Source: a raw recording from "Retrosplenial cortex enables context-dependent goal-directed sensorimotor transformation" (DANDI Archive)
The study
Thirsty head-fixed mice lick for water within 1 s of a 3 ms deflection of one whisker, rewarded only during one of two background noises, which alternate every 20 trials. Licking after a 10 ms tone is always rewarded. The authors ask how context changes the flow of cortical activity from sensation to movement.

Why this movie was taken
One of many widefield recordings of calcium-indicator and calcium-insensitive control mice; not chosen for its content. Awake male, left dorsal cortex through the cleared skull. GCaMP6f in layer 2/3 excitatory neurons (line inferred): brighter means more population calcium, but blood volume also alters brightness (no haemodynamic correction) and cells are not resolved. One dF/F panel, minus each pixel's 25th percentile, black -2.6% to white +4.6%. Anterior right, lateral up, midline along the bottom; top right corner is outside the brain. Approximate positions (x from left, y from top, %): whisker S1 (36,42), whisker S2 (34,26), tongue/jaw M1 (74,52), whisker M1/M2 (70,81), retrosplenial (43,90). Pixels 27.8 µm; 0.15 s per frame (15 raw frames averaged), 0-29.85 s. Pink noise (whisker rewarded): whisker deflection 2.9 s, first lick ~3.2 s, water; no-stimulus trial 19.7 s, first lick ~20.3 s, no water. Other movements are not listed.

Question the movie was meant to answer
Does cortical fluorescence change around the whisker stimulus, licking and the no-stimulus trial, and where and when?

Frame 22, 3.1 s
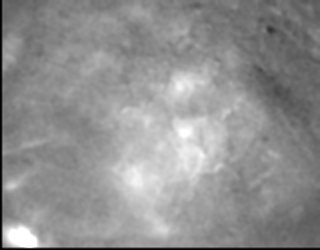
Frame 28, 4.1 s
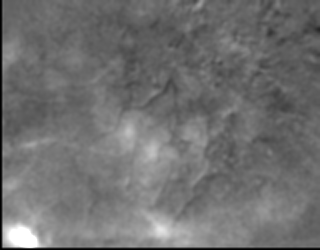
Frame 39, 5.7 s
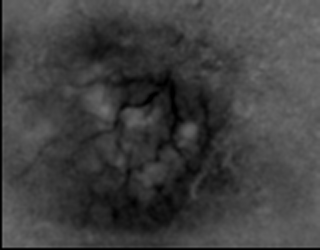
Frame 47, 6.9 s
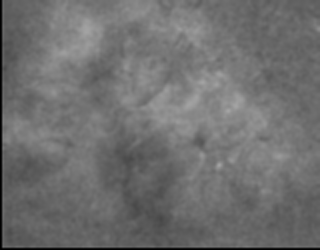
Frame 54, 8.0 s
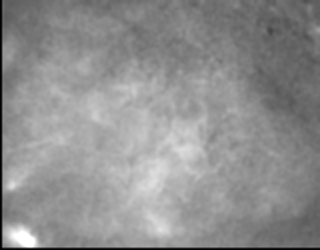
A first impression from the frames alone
The limb bursts that lead to deep troughs occur as tissue shift resolves, suggesting a distinct burst at movement offset. Seen: limb activity comes in two forms. While the posterior-midline spot is bright (3.1-4.2, 8.0-8.4, 11.6-12.2, 15.9 s), limb cortex is active with no deep dark vessel tree immediately afterward. As the spot fades or disappears (5.1, 16.2, 20.4, 27.2 s), a compact and usually very bright limb burst stands nearly alone, and limb cortex falls into a dark trough about 0.4-0.9 s later (5.7, 16.6-17.0, 21.3, 27.8-28.1 s). All four deep troughs in the sheets follow this order, so burst size alone seems a poor predictor. Known: activity dilates vessels after a delay, and body movement shifts the brain. Inference: limb layer 2/3 neurons may fire a release or return-to-posture burst, followed by combined vasodilation and neural quiet. Alternatively, ending a body brace may let blood refill vessels that had been partly emptied. With four sequences and no body video, the association is visible but its cause is open.

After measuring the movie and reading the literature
Dark brain dip after movement is mostly blood
In one 30 s clip the limb area of a mouse's cortex brightened each of five times that a movement-related tissue shift relaxed, but this was seen after only 2 of 18 movement ends in three other calcium movies, whereas a dark dip about a second after movement was common (16 of 20 bouts), also appeared in both mice without a calcium sensor, and is probably mainly a blood-flow effect.

The tests that would settle the cause, blood imaging and body video, do not exist for these files; the test of generality that could be run came out against the first reader's burst.

When a head-fixed mouse moves, its brain shifts slightly, limb cortex becomes active, and blood flow then rises. The first reader proposed that deep dark troughs come after a special limb burst fired as the shift resolves.

The sequence is present in this clip. Four limb troughs (-1.9 to -2.3%) follow full return of the posterior-midline spot; two partial returns give shallow dips. At 5 of 5 abrupt spot drops forelimb cortex brightens within one 0.15 s frame (mean +0.82%), against the mechanical sign, compactly in 4 of 5. None of 10 GFP offsets does this. Something limb-specific, probably calcium, happens here as the shift relaxes. But the test is post hoc, whole-limb signal fails to rise in one of five, and motion sometimes continues after the spot drops: it may be the last stroke of a movement.

It did not generalise. With a general motion index, 3 of 6 offsets in this movie and 2 of 18 in three other GCaMP movies, including another session of this mouse, show a compact rise; most darken. The trigger is not identical, since the spot is not usable in the other mice. Troughs nevertheless followed 16 of 20 GCaMP bouts, 0.98 +/- 0.19 s after motion ended, with depth unrelated to burst size; the search window helps that tightness.

The troughs look vascular. Both GFP movies show movement brightening and dark vessel trees, one while motion is held. Vessels mostly reach half-darkening 0.9-1.5 s after onset; in the main clip this begins with the spot fully raised. Against a simple account, half-darkening preceded motion end in only 8 of 20 GCaMP bouts, GFP troughs are shallower and less time-locked (1.20 +/- 0.50 s), and 4 of 20 bouts, including the largest burst, lack a deep trough. The best reading, inferred, is movement hyperaemia that becomes visible as limb calcium and shift stop, perhaps deepened by neural quiet. Refilling after a brace may contribute.

In the passages read, the source paper analyses neither limbs nor movement offset and describes no haemodynamic correction. The nearest opened work reports movement-linked GFP signals from haemodynamic occlusion (PMC12119086) and selective dilation of limb-cortex arteries (PMC7556878). The trough is a familiar effect, and uncorrected widefield imaging is what produces it. Only the compact rise at spot drops is left, in one clip of one mouse.

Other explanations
1. Separate release / return-to-posture limb burst, additional to the haemodynamic trough (about 15%). FOR: 5 of 5 spot drops with forelimb rise, 4 of 5 compact maps, sign opposite to mechanics, 0 of 10 GFP offsets. AGAINST: 2 of 18 offsets in the other GCaMP movies, where limb usually darkens; 3 of 6 in the main movie with the general index; whole-field motion can persist after the spot drops. An ordinary last limb movement within the bout (about 60% for the compact rises) fits equally well without a new kind of burst. Body video needed; not available.
2. That burst causes the trough (about 10%). AGAINST: troughs without offset bursts (other5, other2, other3), an offset rise without deep trough at 12.3 s, vessel darkening before the 5.0 s burst, GFP troughs. FOR: the four main-movie troughs do follow one.
3. Blood refilling after a brace (about 20% as a contributor). FOR: surface vessels brighten during bouts and darken later in GFP and GCaMP; offset locking; in short bouts vessel darkening follows motion end. AGAINST: vessels darken while shift or motion is held (main 3.6-4.5 s; other3 about 15 s; GFP other4 15-17 s); shift resolved without trough in RD049 at 12-13 s. Needs separate blood imaging.
4. Trough a pure tissue-shift or focus artefact (under 5%): branching vessel pattern remains after motion stops.
5. Calcium silence alone (under 5%): GFP troughs. Silence as an addition is not excluded.

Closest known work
Nearest: PMC12119086 (opened): GFP widefield and two-photon signals change strongly at locomotion onset, attributed mainly to haemodynamic occlusion. Same: movement-related, calcium-independent fluorescence linked to vessels. Differs: V1/ACC, onset-aligned, no limb offset.
PMC7556878 (opened): locomotion dilates arteries selectively in forelimb/hindlimb S1, with sustained local neural activity. Same region and mechanism; differs: arteriole diameter, no fluorescence trough at offset.
PMC11931294 (opened): draining and meningeal veins lose haemoglobin early at locomotion onset, before the cortical rise. Compatible with vessel brightening in bouts; no offset refill test seen.
PMC10120783 (opened): haemodynamically corrected widefield calcium at locomotion stopping; anterior M2 rises at and after spontaneous stopping, activity falls below rest after motorised stopping. Differs: M2, no compact limb burst, no vessel trough.
PMC10097678 (abstract only): widefield responses to passive forelimb displacement; a lead only.
Left as new: only the compact forelimb rise at 5 of 5 spot drops in one clip.

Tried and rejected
Spot as indicator elsewhere: weak or not comparable in other movies, so a high-pass frame-difference motion index outside the limb area was used; the failed replication therefore does not use the identical trigger. Burst amplitude (rho -0.16) and bout duration (rho -0.03) do not predict trough depth in 20 GCaMP bouts; same null in 7 GFP bouts. GFP offsets as a mechanical source of the compact patch: rejected for the 10 offsets examined, maps diffuse or vessel-shaped. Index drifts; other4 has a merged 5 s bout, and the 4.65 s end in the main movie is early, since frames outside the brain still flicker at 5.4 s.
Processing: 15-frame averaging (0.15 s) limits latency precision and can blend a spot drop with limb activity in one frame. Per-pixel 25th-percentile subtraction shifts zero but cannot create the time course; absolute depths are not comparable between clips. Clipping flattens the spot (top) and the forelimb trough at 28 s (bottom). The 30 s excerpt gives few events and cut off the cause of the opening trough. Widefield projection mixes blood, depth and calcium, and is exactly what could produce the trough.
Last two literature searches were refused; absence from print is not exhaustively tested.

